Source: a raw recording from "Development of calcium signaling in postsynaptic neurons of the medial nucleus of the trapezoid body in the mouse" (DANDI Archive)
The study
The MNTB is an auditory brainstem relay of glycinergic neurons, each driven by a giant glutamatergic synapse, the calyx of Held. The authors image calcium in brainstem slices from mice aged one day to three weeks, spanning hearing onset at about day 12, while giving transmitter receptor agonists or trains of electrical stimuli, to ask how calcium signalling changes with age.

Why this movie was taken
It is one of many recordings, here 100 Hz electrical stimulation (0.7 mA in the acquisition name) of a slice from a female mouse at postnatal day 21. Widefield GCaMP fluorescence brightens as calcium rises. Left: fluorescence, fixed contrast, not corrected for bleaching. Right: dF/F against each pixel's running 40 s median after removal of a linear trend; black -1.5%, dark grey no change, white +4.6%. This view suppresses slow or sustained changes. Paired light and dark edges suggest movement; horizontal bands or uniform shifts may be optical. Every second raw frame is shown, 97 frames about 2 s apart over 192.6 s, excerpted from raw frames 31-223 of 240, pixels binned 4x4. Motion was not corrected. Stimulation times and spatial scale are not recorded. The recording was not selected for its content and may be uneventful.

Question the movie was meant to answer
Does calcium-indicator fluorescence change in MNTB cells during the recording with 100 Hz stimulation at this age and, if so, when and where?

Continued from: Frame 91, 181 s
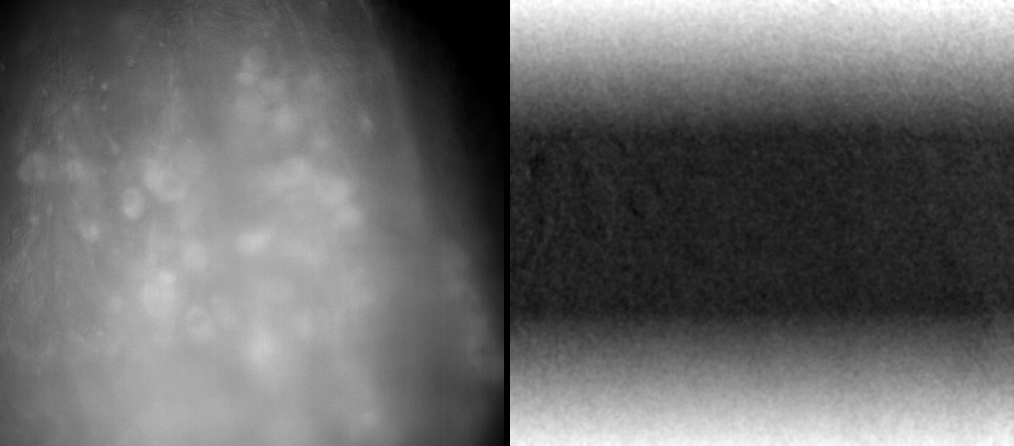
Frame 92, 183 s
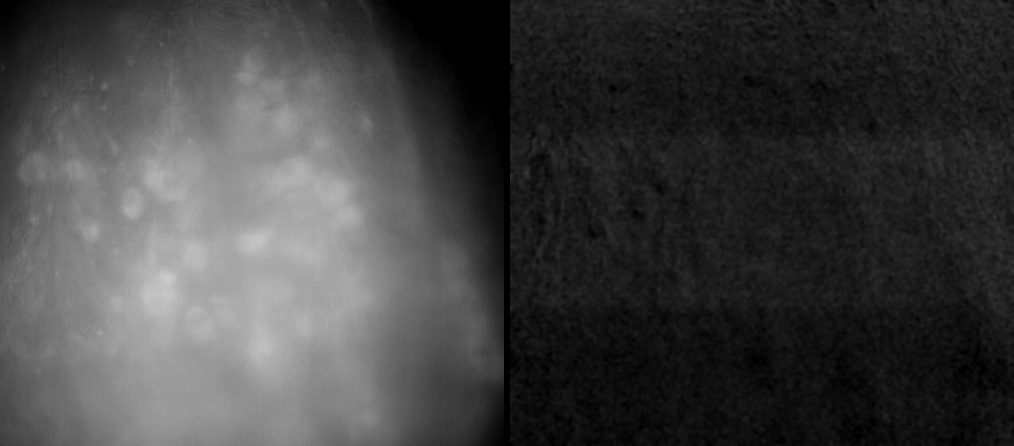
The principal neurons still show no cell-specific calcium rise. At 183 s no soma fills in above its surroundings, and the cell below the elongated one remains at its faded level. Somata, neuropil and dim tissue all lie roughly 1% below baseline, and the outer zones fell there from above scale within 2 s. Calcium extrusion would not bring separate cells and dim tissue down together, so this is again optical. Most of the field remains on scale, so a lasting somatic load from a train should still show, though a small, quickly cleared P21 transient could be missed.

Small dark marks now sit on the same side of several bright cells scattered through the nucleus, including a broader, fainter one beside the blurred low cell, with fine streaks along fibres at the slice edge. Cells losing calcium should darken throughout, so this shared direction strengthens the slice-shift reading of the dark crescent at 181 s. No stimulus response need be involved.

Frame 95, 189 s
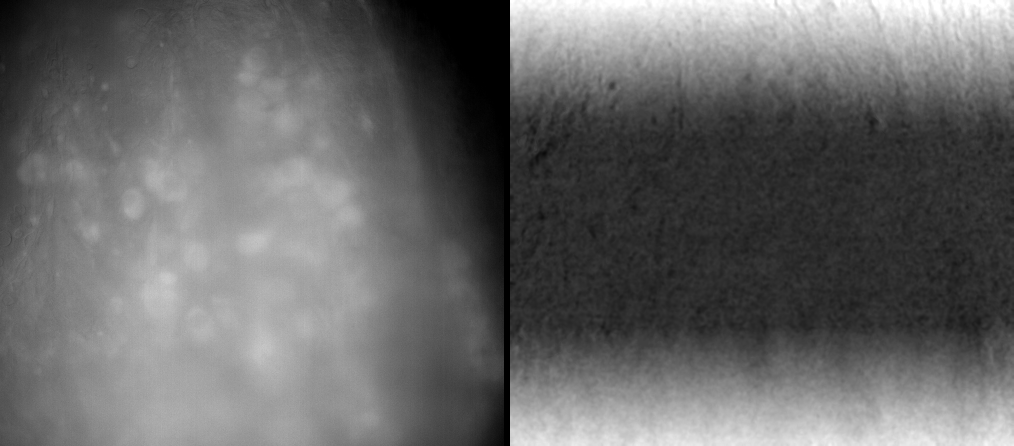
The principal neurons still show no calcium rise that can be separated from movement. At 185-187 s the bright oval cell and the brightest cell mass farther down turn very slightly light inside, which could by itself suggest calcium entry. Each, however, has a dark margin on the same side, and both light patches are lost by 189 s, leaving only small dark traces by the oval cell. Two cells whose light and dark edges point the same way more likely moved together, or changed focus, than received synaptic calcium loads. The dark patch beside the blurred low cell also lasts through 187 s, consistent with the slice staying displaced for several seconds.

The cell below the elongated one stays faded. At 189 s the outer zones jump up across cells and dim tissue alike, again optically, obscuring somata there. In the readable central zone no soma fills in, so a train here left no detectable load, though a brief P21 transient could still be missed.

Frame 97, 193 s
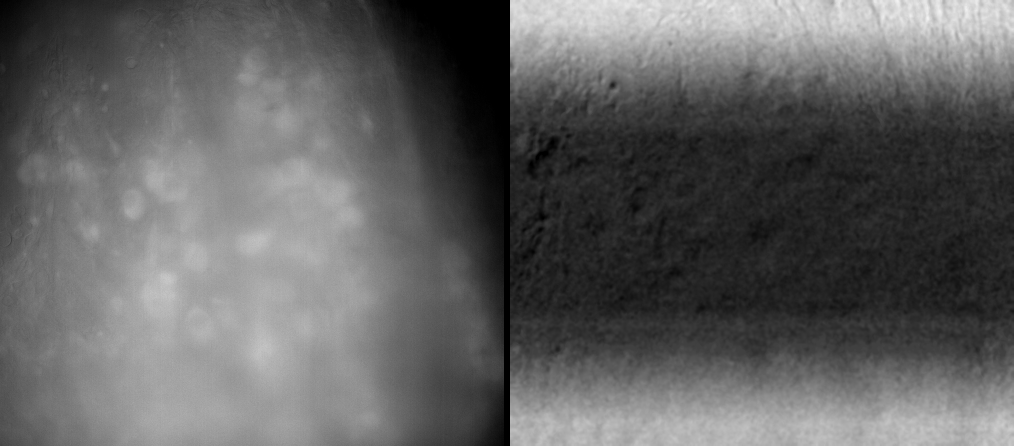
The principal neurons end the recording without a calcium rise that can be told apart from movement. At 191 s nearly the whole nucleus is on scale and no soma or cluster fills in; the blurred low cell shows a dark patch on one side and a faint light strip on the other, as a displaced bright cell would.

By 193 s the dark margins deepen around the bright oval cell and the cells near the slice edge, as the slice goes on sliding. The bright elongated cell also gains a dark patch along its upper margin, with at most a trace of light below, which fits the same displacement. The cell just beneath it is still about 1.7% fainter against its surroundings than in the first 50 s, so its loss lasted more than two minutes, and the outlying round body remains only as a compact spot. Neither recovers, as neurons clearing a synaptic calcium load and returning to rest would.

The outer zones rise again across cells and dim tissue, optically. Overall, no convincing somatic response to 100 Hz stimulation is seen. Strong P21 calcium handling, unrecruited axons, unhealthy cells or limited sensitivity could each explain this, and unknown stimulus times prevent choosing between them.

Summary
MNTB principal neurons are glycinergic relay cells, each driven by one calyx of Held. From other work, calyx glutamate triggers spikes, and calcium enters through voltage-gated channels and some glutamate receptors. By P21, brief spikes and strong buffering and extrusion should keep somatic calcium loads small.

Here the GCaMP-expressing somata showed no calcium rise, together or singly. What a few cells did was fade. The cell just below the bright elongated one held steady until about 55 s, then lost fluorescence with a time constant near 20 s, ending about 1.7% fainter against its surroundings, without recovery. The light patch over it in dF/F at 52-66 s was this loss seen against a falling baseline. A blurred cell nearer the dim edge faded by about 0.7% from 18 s. An outlying round body faded away from about 120 s, leaving a compact bright spot. These losses suggest damaged cells leaking indicator, though falling resting calcium or focus could contribute.

Fluorescence also changed across the whole slice: it fell about 5% at 84-88 s and stayed low, regained about 3.5% by 140 s, then declined again. Somata and dim tissue changed alike, so light, bath or focus is the likely cause. The slice slid sideways mainly at 124-134 s, and moved again from about 180 s.

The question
The movie answers this only partly. Fluorescence changed, but no rise can be assigned to stimulated MNTB neurons. Judged against its own surroundings, no sampled soma rose by more than about 0.25% at any time. In a P7 slice from the same study, driven at 100 Hz, a few somata rose 2-5% above theirs from about 92 s, so a response of that size and duration would have shown here. If this slice was stimulated at a similar time, the train fell near its own 84-98 s optical disturbance. Transients cleared between samples, small responses in blurred cells and changes shared by cells and neuropil could all be missed, so this does not show that P21 neurons fail to respond.

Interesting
1. The cell below the elongated one faded abruptly and alone. Membrane failure with loss of soluble GCaMP, or calcium falling from an overloaded level, could do this. In neonatal cortical slices, calcium-loaded, GCaMP-filled neurons and dead cells are concentrated near the cut surface, and filled neurons do not join evoked activity (PMC11232372). The fading is clear; its cause is uncertain. Adding propidium iodide and a calcium-insensitive red protein would separate leakage from a calcium fall.

2. The outlying round body lost its even glow while a compact spot appeared at its margin. A dying cell or bleb with a condensed remnant fits, but focus also changed nearby. Confidence is moderate that the body vanished, low for why. Confocal stacks with nuclear and viability dyes would test this.

3. Some somata look ring-like with dim centres, whereas others look filled. GCaMP excluded from the nucleus could explain the rings, and filled cells may be out of focus, overexpressing or unhealthy. One ring in the lower clusters is present from the start; others, including a cell in the uppermost pair, become clearer as bright filling fades or focus drifts. If many cells here are compromised, the missing response could reflect slice health as much as mature calcium handling. Logged pulses, with a known agonist at the end to test responsiveness, would separate these.

